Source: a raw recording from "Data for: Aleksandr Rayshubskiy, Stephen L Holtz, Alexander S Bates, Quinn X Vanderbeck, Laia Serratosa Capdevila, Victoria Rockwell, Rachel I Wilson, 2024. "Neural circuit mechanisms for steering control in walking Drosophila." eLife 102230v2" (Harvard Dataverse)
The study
The authors investigate neural circuits for steering in walking Drosophila. This part of the archive holds 177 volumetric two-photon trials of the central complex, from four experimental and four control flies.

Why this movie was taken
It is one trial of that collection (experimental fly 19, trial 20), not picked for its content. From file labels, E-PG compass neurons are inferred to express the calcium indicator GCaMP6f and P-EN1 neurons the ATP-gated channel P2X2; controls lack the P-EN1 driver. The fly is inferred to be tethered on a ball; walking is not shown. Top: green, inferred GCaMP6f; magenta, red detector, source unknown. Bottom: green dF/F of the same field, black-red-yellow-white for 0 to 2.0, baseline each pixel's 20th percentile. Pulses inferred to be pump puffs (presumably ATP; dose and site not recorded) at 10.5, 33.2 and 48.1 s. 250 frames, 0.2421 s apart, 0 to 60.5 s. Each frame averages 3 volumes of 16 planes (nominal step 5 µm), so depths overlap. Smoothed; no motion correction, so brain movement can also change dF/F. The neuropil is not named; orientation and pixel size are unknown.

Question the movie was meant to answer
Does the green signal change over the trial, where, and does any change bear a relation to the puff times?

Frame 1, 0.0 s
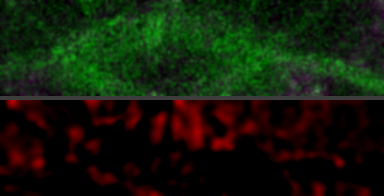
E-PG neurons are the fly's compass cells. In other work, their dendrites tile the ellipsoid body and their axons reach the protocerebral bridge and the gall, and recurrent excitation with broad inhibition confines activity to one "bump" in the ellipsoid body, repeated in each half of the bridge, whose position tracks heading. P-EN1 neurons receive turning signals and project back to the ellipsoid body with an offset, so their activity pushes the bump around as the fly turns. Here P-EN1 cells are inferred to carry P2X2, a cation channel that fly neurons normally lack, so puffed ATP should depolarize them and could shift the compass without a real turn. GCaMP6f would report the downstream effect in E-PG calcium.

At this moment, more than 10 s before the first puff, the network is unperturbed within this trial. E-PG processes form a broad, arched band around a dark centre, which suits an ellipsoid body whose lower part leaves the field better than the handlebar-shaped bridge. Calcium is at most modestly above baseline, in scattered patches around the crest and beyond the band. Because the brain sits slightly displaced here and dim baseline makes dF/F noisy, I cannot identify a compass bump or heading from this frame alone.

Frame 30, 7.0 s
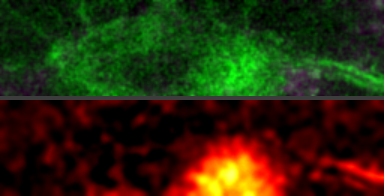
The E-PG network is already shifting its activity several seconds before the first puff, so it moves without ATP. Calcium first spans the crest and the shoulder nearest the thin fibre bundle (1.0 to 1.9 s), gathers low in that bundle-side arm by 2.2 s, and passes to the opposite arm by 2.7 s while the lower rim between them brightens slightly. This far-arm focus holds for about 4 s, dipping at 5.6 s during a brief brain lurch and recovering by 6.3 s. By 7.0 s it has given way to a much stronger focus in the bundle-side arm, where dF/F suggests fluorescence more than double baseline.

One dominant focus around a dark centre fits a compass bump in a partly imaged ellipsoid body, and the order crest, bundle-side arm, lower rim, far arm fits a bump travelling around the ring. Recurrent excitation with broad inhibition would explain why one arm quiets when the other is active. The shifts may follow turning, but walking is not shown. The last focus also brightens in the raw signal while the arch keeps its outline, arguing against brain movement; the fibre bundle, perhaps E-PG axons, shifts, so its dF/F is less trustworthy.

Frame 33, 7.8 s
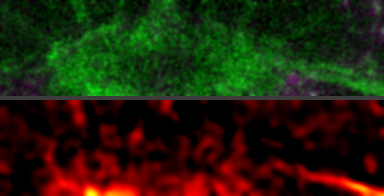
The E-PG network lets go of one focus and starts building another, still almost 3 s before the first puff. Calcium in the arm nearest the fibre bundle peaks around 7.3 s, then collapses to near baseline within about half a second, roughly as fast as GCaMP6f can follow. As it falls, E-PG processes low in the opposite arm brighten in both raw signal and dF/F, right at the edge of the field.

Nothing lights up along the arch between the arms, so the bump either jumped or, more probably, travelled through the part of the ring outside the field, as it might during a fast turn. Competition through broad inhibition would quiet the old site as the new one rises.

The brain also moves: the fibre bundle slides toward the field edge and thin outlines flare in dF/F, so those streaks are not reliable calcium signals. That sideways shift is too small to remove the whole old focus, although a depth shift could exaggerate its loss.

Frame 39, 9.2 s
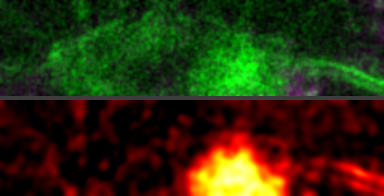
The E-PG network swings its activity to one arm and back in under 2 s, with more than a second still to go before the first puff. Calcium in the arm away from the fibre bundle builds to a peak around 8.3 s and fades by 8.7 s, when neither arm is strong. By the next sample the arm nearest the bundle has flared, and at 9.2 s it is brighter still in raw signal and dF/F, while the other arm is near baseline.

The top of the arch again stays quiet, which favours a bump passing through the unseen part of the ring, probably during fast turns, though a jump faster than the sampling remains possible. The low point at 8.7 s fits that passage, but also one site losing drive before the other ignites.

The bundle shifts and returns over the same interval, so brain movement may distort amplitudes, but it would not easily produce such a broad raw brightening. Large, rapid shifts are therefore this network's pre-puff behaviour, so a similar shift after a puff would not by itself implicate ATP.

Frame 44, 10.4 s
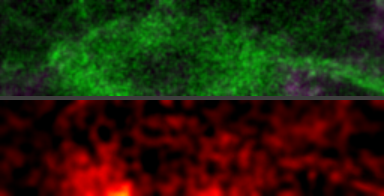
The E-PG network moves its activity up the bundle-side arm and onto the crest, then loses that focus as the first puff arrives. Calcium in the arm nearest the fibre bundle drops sharply by 9.5 s, then holds at a moderate level through 10.0 s. At 10.2 s the focus sits higher in that arm and spreads weakly into the crest. By 10.4 s both have dimmed while E-PG processes low in the opposite arm brighten in raw signal and dF/F.

The climb fits a bump travelling around the visible arch, as when P-EN1 input pushes it during a turn. Its last step is less clear: the new focus appears at the field's lower edge, without activity first running down the far shoulder, so the bump may have been replaced rather than carried across. My preference for an unseen route applies at most to the earlier shifts.

The decline and the spread to the crest precede the 10.5 s puff, so ATP did not start them. The 10.4 s sample averages about a quarter of a second and so spans the puff itself; its new low focus cannot be counted as pre-puff and could be the start of a response.

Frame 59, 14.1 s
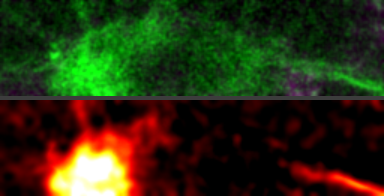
The E-PG network recruits the lower rim of the ring right after the 10.5 s puff, then swings between arms and concentrates into the strongest focus noted so far. Calcium along the rim between the arms climbs within about 0.4 s of the puff, peaks near 11.4 s at a mean dF/F of about 1.1, and subsides by 12.6 s; in the 10 s before the puff this rim never exceeded about 0.4. The peak sits first toward the arm away from the fibre bundle and at 11.7 s toward the bundle side, with the crest silent. This is the best evidence yet for a ring whose lower part can carry the bump, as I suspected for the early shifts.

The far arm leads from 12.1 to 12.6 s, the bundle-side arm briefly takes over around 13.1 to 13.3 s, and samples with both arms active (12.9 and 13.6 s) mark these handovers, probably blurred by averaging. By 14.1 s the far arm exceeds triple baseline and the bundle-side arm is silent, as expected if inhibition lets one site win.

The rim activation is the part closest to the puff in time and unlike anything before it, so P-EN1 drive through P2X2 is plausible, though one event cannot show it. The 14.1 s surge comes 3.6 s later and resembles earlier arm swings. The rim brightens in the raw signal while the brain shifts little, supporting real calcium; a depth shift cannot be excluded.

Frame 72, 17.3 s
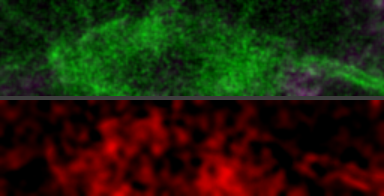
The E-PG network holds its activity in one place for about 1.5 s, then lets it fade without a clear successor. From 14.1 to 15.6 s the arm away from the fibre bundle stays strongly active while the opposite arm is quiet, as expected if recurrent excitation sustains a bump and inhibition silences its rivals. The focus reaches toward the crest at 14.6 and 15.6 s but not at 15.1 s, so it may wobble slightly rather than travel.

By 16.3 s calcium has fallen sharply, leaving its strongest remnant along the lower field edge. By 17.3 s only weak activity remains in both arms. The bump may have slipped into the unseen lower ring, or weakened; in other work, E-PG bump amplitude rises with turning speed, so slower turning could lower it [PMC5440168]. The raw signal dims too, but thin outlines and the bundle flare at 16.3 s, so brain movement may contribute.

This decline starts more than 5 s after the puff, giving no clear link to ATP.

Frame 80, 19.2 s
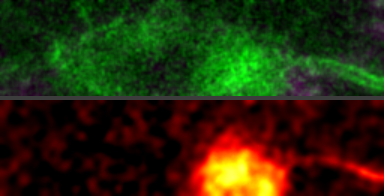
The E-PG network recovers from its weak state, rebuilding a single focus in one arm and then switching it to the other. By 17.5 s calcium gathers low in the arm away from the fibre bundle and stays there for about a second, strongest at 18.5 s. By 19.0 s that arm is near baseline and the bundle-side arm is active. At 19.2 s the bundle-side arm exceeds double baseline, with broad raw brightening. The dip at 17.3 s was therefore brief, probably a pause or a partial excursion, since activity returned to the same arm.

The slow build followed by a fast handover fits a bump sustained by recurrent excitation, then driven by a strong turn input. The crest stays quiet and the new focus first appears along the lower field edge, favouring passage through the lower ring, though a jump remains possible.

The bundle's thin streak could be axonal calcium or movement. At more than 8 s after the puff, this switch resembles the pre-puff ones and does not implicate ATP.

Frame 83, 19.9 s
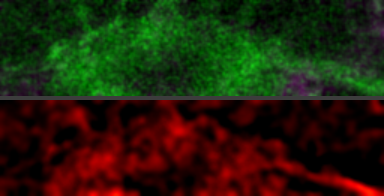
The E-PG network loses the focus it had just built, and no comparably strong one replaces it. Calcium in the bundle-side arm falls from its 19.2 s peak to a moderate level by 19.7 s and a weak one by 19.9 s. That is close to how fast GCaMP6f clears in other neurons, so firing there probably dropped abruptly soon after the peak.

The crest shows a faint patch at 19.4 s, and by 19.9 s low activity is spread over crest and both arms, slightly higher low in the far arm. This could be a bump starting back toward that arm, smeared by averaging, or a brief loss of the single-winner state, as at 17.3 s. The even spread does not show a clear route.

The fibre bundle blurs, then sharpens in a shifted position while the arm is quiet, which favours movement over axonal calcium for its streak; movement may also exaggerate the arm's fall. More than 9 s after the puff, ATP is an unlikely direct cause.

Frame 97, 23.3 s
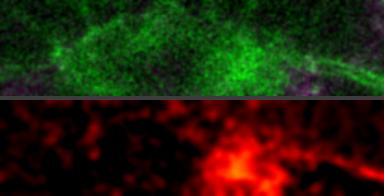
The E-PG network resolves its diffuse state into one focus in the bundle-side arm, lets it weaken, then rebuilds it there. At 20.4 s calcium is raised in both the crest and this arm. By 21.1 s the arm dominates, with a tail toward the crest, and by 21.6 s the weaker focus sits lower. That sequence fits a bump travelling down from the crest, so the even spread at 19.9 s was probably not the start of a return to the far arm, which instead goes quiet.

The focus fades to a low remnant by 22.8 s, then reaches roughly double baseline by 23.3 s, with broad raw brightening. The bump may have slipped into the unseen lower ring and come back, or stayed put while its amplitude dipped. The low remnant and same-arm recovery fit either; changing walking drive is a guess.

The bundle's shifting streak remains suspect. Nearly 13 s after the puff, this recovery gives no evidence for ATP.

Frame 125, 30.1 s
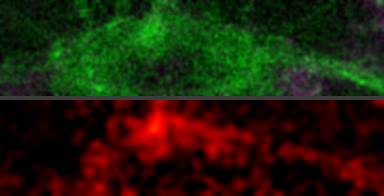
The E-PG network keeps its activity in one arm for several seconds at moderate strength, then moves it up over the shoulder to the crest, where earlier notes saw only weak or passing activity. From 23.3 to 25.5 s the bundle-side arm stays moderately active, never clearly beyond double baseline, while the far arm is quiet, as expected from recurrent excitation with broad inhibition. The focus nearly disappears at 25.8 s, sits lower by 26.7 s, is weak again at 27.9 s, and is back in the same arm by 28.9 s. These repeated dips and recoveries again fit either brief excursions into the unseen lower ring or losses of amplitude.

Activity then climbs in order: at 29.4 s it sits on the bundle-side shoulder, at 29.9 s both crest and arm are active, and by 30.1 s the crest leads, with a tail down the shoulder and weaker patches in the far arm. That sequence fits a bump travelling over the visible arch, with lingering calcium or averaging leaving the tail. The crest's raw brightening supports real calcium, though movement may contribute to the streak above it.

This shift comes about 3 s before the second puff and nearly 20 s after the first, so ATP is an unlikely trigger.

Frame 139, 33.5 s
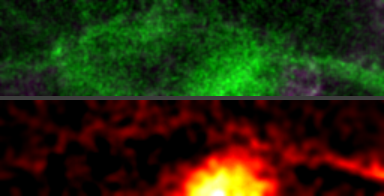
The E-PG network drops into a weak, poorly resolved state for about two seconds, starts a moderate focus high in the bundle-side arm, and then, as the second puff arrives, moves into an intense focus on the lower rim. The crest dims by 30.6 s, returns at 31.3 s with weak activity low in the far arm, and gives way to a faint far-arm patch by 31.8 s. By 32.3 s calcium is low in both arms, so a bump passing the crest toward the far arm is possible but not established.

At 33.0 s the bundle-side shoulder and upper arm already lead, while the lower rim between the arms is silent. By 33.5 s the shoulder has dimmed and the focus sits at the lower field edge, approaching triple baseline with broad raw brightening while the other arm is quiet, as expected if inhibition suppresses the old site.

The moderate build-up in the upper arm starts before the 33.2 s puff, so ATP did not initiate it. The drop to the lower rim follows the puff within about 0.3 s, and the first puff was also followed by lower-rim activity, which makes P-EN1 drive through P2X2 a good candidate for this second step. A coincidence remains possible, because unprompted surges have been similarly fast. The bundle's flare may be movement or axonal calcium.

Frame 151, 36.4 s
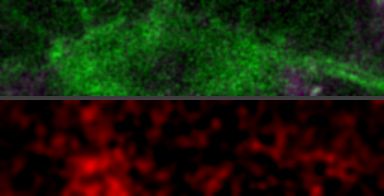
The E-PG network drives its bundle-side focus to a peak just over a second after the second puff, then shuts it down and only weakly re-forms activity in the far arm. The lower rim between the arms peaks first, near 34.0 s, and the focus then strengthens higher in the bundle-side arm until 34.5 s, when a broad core reaches the top of the dF/F scale, at least triple baseline. The focus is slightly weaker and higher in the arm at 35.0 s. It collapses by 35.5 s, when the far arm brightens at its lower edge while the crest stays quiet. Both sites are weak at 36.0 s, and by 36.4 s modest activity remains mainly in the far arm.

The residual signal in the old arm at 35.5 s may be GCaMP6f clearing after a handover through the lower ring. The weak new focus suggests low network drive, or a bump largely outside the field.

The rim peaked 0.7 to 0.9 s after both puffs so far and at about the same strength, although the focus leaned toward the far arm the first time and the bundle-side arm this time. That repeat fits transient P-EN1 input to the lower ring, followed by recurrent dynamics that carry the bump onward. The fibre at the outer end of the bundle also brightens with the rim after both puffs, so axonal calcium is plausible, though a depth shift remains possible.

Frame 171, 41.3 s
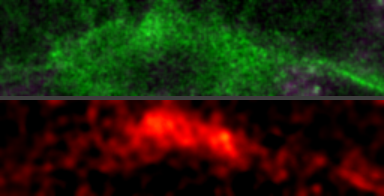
The E-PG network rebuilds a strong focus in the far arm, then shifts it over the crest, the clearest sign so far that the bump can travel along the visible arch. At 37.2 s calcium is brightest at that arm's lower edge, consistent with entry from the unseen lower ring. It stays moderate at 38.1 s, becomes weak and spread between arm and crest at 38.9 s, then more than doubles baseline in the arm by 39.6 s. The brain lurches at about 39.8 to 40.1 s, just as activity leaves the arm, so those samples are distorted; but once it settles, activity bridges arm and crest, the crest leads by 40.6 s, and by 41.3 s it reaches the bundle-side shoulder while the far arm is quiet.

This ordered advance fits P-EN1 input pushing a recurrently sustained bump during a turn, though walking is unseen. The two peaks at 41.3 s may be one broad bump blurred by averaging. Raw crest brightening supports real calcium.

The bundle's weak streak at 41.3 s appears without a strong bundle-side arm focus, so it is not a clean readout of that arm. Six to eight seconds after the second puff, direct ATP drive is unlikely.

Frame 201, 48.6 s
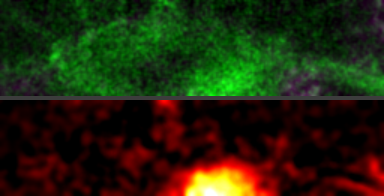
The E-PG network keeps one broad, moderate bump over the crest and bundle-side shoulder until the third puff, then abandons it within half a second for an intense focus on the opposite, lower side of the ring, beside the bundle-side arm. From 41.3 to 46.2 s the peak wobbles between crest and shoulder, joining into one band at 44.9 s, so the two peaks at 41.3 s were probably a single bump, held by recurrent excitation. It weakens and spreads around 47.4 s but gathers again on the crest just before the puff. In the first sample after the 48.1 s puff the crest is still active and a weak second focus appears at the lower edge; by 48.6 s that focus reaches at least triple baseline and the crest is nearly quiet.

For that one sample two separate sites are active with the arm between them quiet, so the bump probably jumped: a new site was driven and inhibition then silenced the old one, rather than activity sliding around the arch.

This is the strongest case yet for ATP. The onset is caught within about 0.3 s of the puff, nothing at that site anticipated it, and lower-rim activity has now followed all three puffs. In other work, activating P-ENs reliably evokes calcium transients in E-PG cells [PMC5440168]. The brain shifts little here, and movement would not easily explain such broad raw brightening.

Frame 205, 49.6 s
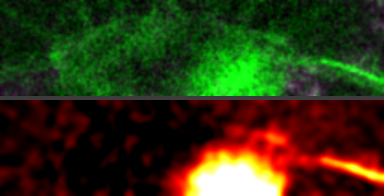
The E-PG network keeps strengthening its one winning focus for about 1.5 s after the third puff, so the new site is being actively driven. The saturated dF/F core widens in steps along the lower rim, which peaks about 0.8 s after the puff, then by 49.6 s expands up into the bundle-side arm. Broad raw brightening accompanies it, while crest and far arm fall near baseline, as expected if inhibition tightens around the winner. GCaMP6f rises faster than this, so E-PG firing probably kept climbing or spread to neighbouring cells. The upward shift suggests a bump drifting out of the unseen lower ring. The true peak is hidden because the scale clips.

The rim peaked at a similar delay and strength after all three puffs, and these are its three largest episodes so far; after the second, too, the focus then grew in this arm to a peak about 1.3 s after the puff. Lingering ATP on P2X2 could sustain P-EN1 input, so the repeat strengthens the ATP case, although where the bump goes next differs: it moved toward the far arm after the first puff.

The bundle merges from two strands into one bright streak, and the arch's outer rim flares as a thin line. Similar fibre brightening followed the earlier puffs while the brain moved little, which suits axonal calcium, but a small depth shift could contribute.

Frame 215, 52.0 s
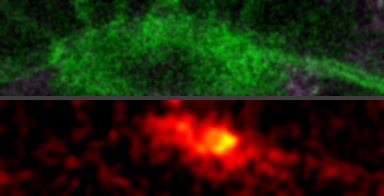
The E-PG network carries its intense focus up out of the lower ring and back toward the position it held before the third puff. The core rises into the bundle-side arm by 50.1 s and is still near the top of the dF/F scale at 50.3 s, then drops to roughly double baseline by 50.8 s. It lingers in the arm through 51.5 s, and by 52.0 s it peaks at the shoulder with a tail to the crest, while the far arm stays quiet. This ordered advance supports the drift suggested at 49.6 s and fits a recurrently sustained bump moving through neighbouring E-PG cells.

The surge fading and the bump returning within 4 s would suit a transient ATP-driven displacement as P2X2 drive wanes. In other work, flies turn to undo such displacements, but walking is unseen here, and similar spontaneous travel occurred before this puff.

The bundle's streak fades with the core, which suits axonal calcium, but its return to two strands also suggests movement.

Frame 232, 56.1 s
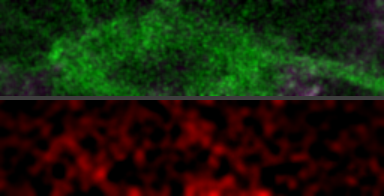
The E-PG network holds one bump in the bundle-side arm for about three more seconds, then lets it collapse to weak, scattered activity. Calcium at the shoulder strengthens to well over double baseline at 52.7 s, spreads toward the crest by 53.9 s, and gathers lower in the arm at 54.7 s, with broad raw brightening. The far arm stays quiet, as expected if recurrent excitation sustains one bump that wobbles through neighbouring cells. The focus weakens by 55.4 s and is gone by 56.1 s, leaving modest remnants along the lower field edge and in the far arm.

The bump may have slipped into the unseen lower ring, or lost amplitude, perhaps because walking drive fell. Similar fades occurred earlier without a puff, and this one comes 7 to 8 s after the third, so ATP is an unlikely direct cause.

At 55.4 s the bundle blurs and shifts while the far arm's outline flares in dF/F, so movement probably exaggerates the initial fading and makes the bundle's streak unreliable.

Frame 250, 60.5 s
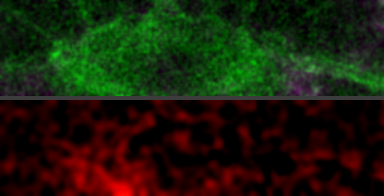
The E-PG network stays in a low-amplitude state to the end of the trial, rebuilding only a modest, unsteady focus low in the far arm. Calcium rises there at 56.9 s, with a weaker patch in the opposite arm, and is diffuse by 58.3 s. At 59.0 s the far arm alone leads, its raw signal brighter at the lower edge but still below double baseline. Both arms are active at 59.8 s, then the far arm leads again at 60.5 s while the crest stays quiet.

The two sites may flank a bump centred in the unseen lower ring, or weak drive may leave competition unresolved; reduced walking is a guess.

More than 8 s after the third puff, direct ATP drive is unlikely. Across the trial, E-PG calcium shifts with and without puffs, but one feature keeps time with them: the lower rim between the arms lights up within about half a second of each puff, more strongly than at any other time. That fits ATP acting through P-EN1 cells on one region of the ring, while three puffs in one trial, with walking unseen, cannot by themselves establish the cause.

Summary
E-PG compass neurons concentrate their calcium in one main focus that shifts between sites, fitting a bump in a partly imaged ellipsoid body. In other work, recurrent excitation sustains this bump, broad inhibition silences rivals, and P-EN1 input pushes it during turns. Before the first puff (10.5 s), the network already switched its focus repeatedly between the two arms of the visible arch. Just after that puff the lower rim between the arms lit up, peaking near 11.4 s; a very strong focus then formed in the far arm, away from the fibre bundle, at 14.1 s and held until about 15.6 s. The bundle-side arm led, at moderate strength, for most of 20.7 to 29 s. A moderate focus high in that arm preceded the second puff (33.2 s); by 33.5 s activity had dropped to the lower rim, and it peaked beside the bundle-side arm at 34.5 s. Activity later crossed from the far arm over the crest (39.6 to 41.3 s) and stayed on crest and shoulder until the third puff (48.1 s). An intense focus then appeared on the lower rim, strengthened until 49.6 s, and moved back to the shoulder by 52.0 s. By 56.1 s the network had become weak, and it stayed so to the end.

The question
Yes, the signal changes, and one change is related to the puffs. E-PG calcium shifts mainly between the two arms and less often at the crest, and many of these shifts occur without puffs. The lower rim behaves differently: it brightens within about 0.3 to 0.5 s of every puff, peaks 0.7 to 0.9 s after it at a mean dF/F of 1.0 to 1.1, and reaches such values at no other time. The third puff is clearest: the crest was active up to the puff, and the rim focus appeared within about 0.3 s while the crest was still lit, so the bump probably jumped. Before the second puff a focus was already building higher in the bundle-side arm, but the move to the lower rim came after it. Later events, including the 14.1 s surge, show no fixed timing. Companion trials point the same way: two trials from other experimental flies show a consistent focus low in the ring after puffs, whereas two control trials with eight puffs each show no consistent response, only occasional spontaneous-looking changes. This supports ATP acting through P-EN1 cells on one region of the ring. It is not proof: there are few puffs, the imaged part of the ring differs between flies, walking is unseen, and depth movement is uncorrected, although the brain moved little in-plane around the puffs.

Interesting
1. The bump both travels and jumps. It moves in order along the visible arch (29.4 to 30.1 s, 39.6 to 41.3 s, 50.1 to 52.0 s), but other arm changes leave the crest quiet (7.3 to 7.8 s, 18.5 to 19.2 s) and probably pass through the lower ring, where foci often first appear. After the third puff, crest and lower rim are briefly active together, which favours a jump. Faster imaging of the whole ring with ball tracking would test this.

2. After reaching the lower rim, the network takes different paths: toward the far arm after the first puff, up the bundle-side arm after the second and third, with an ordered return to the earlier position within 4 s after the third. The return could be the fly correcting an imposed heading error or the network relaxing as ATP clears. Ball tracking would separate these.

3. The fibre bundles may carry E-PG axonal calcium, perhaps toward the gall. When the brain is still, the bright bundle follows mainly the arm beside it (correlation about 0.6, against 0.1 for the far arm), and the fainter fibres on the other side follow the far arm. Abrupt brain shifts still make single flares unreliable. Motion-corrected imaging with a structural marker would test this.

4. The E-PG network twice loses its strong focus without a puff (17.3 s and 56.1 to 60.5 s). The fading is clear, but reduced drive or a bump outside the field could each explain it. Whole-ring imaging with walking speed would tell them apart.

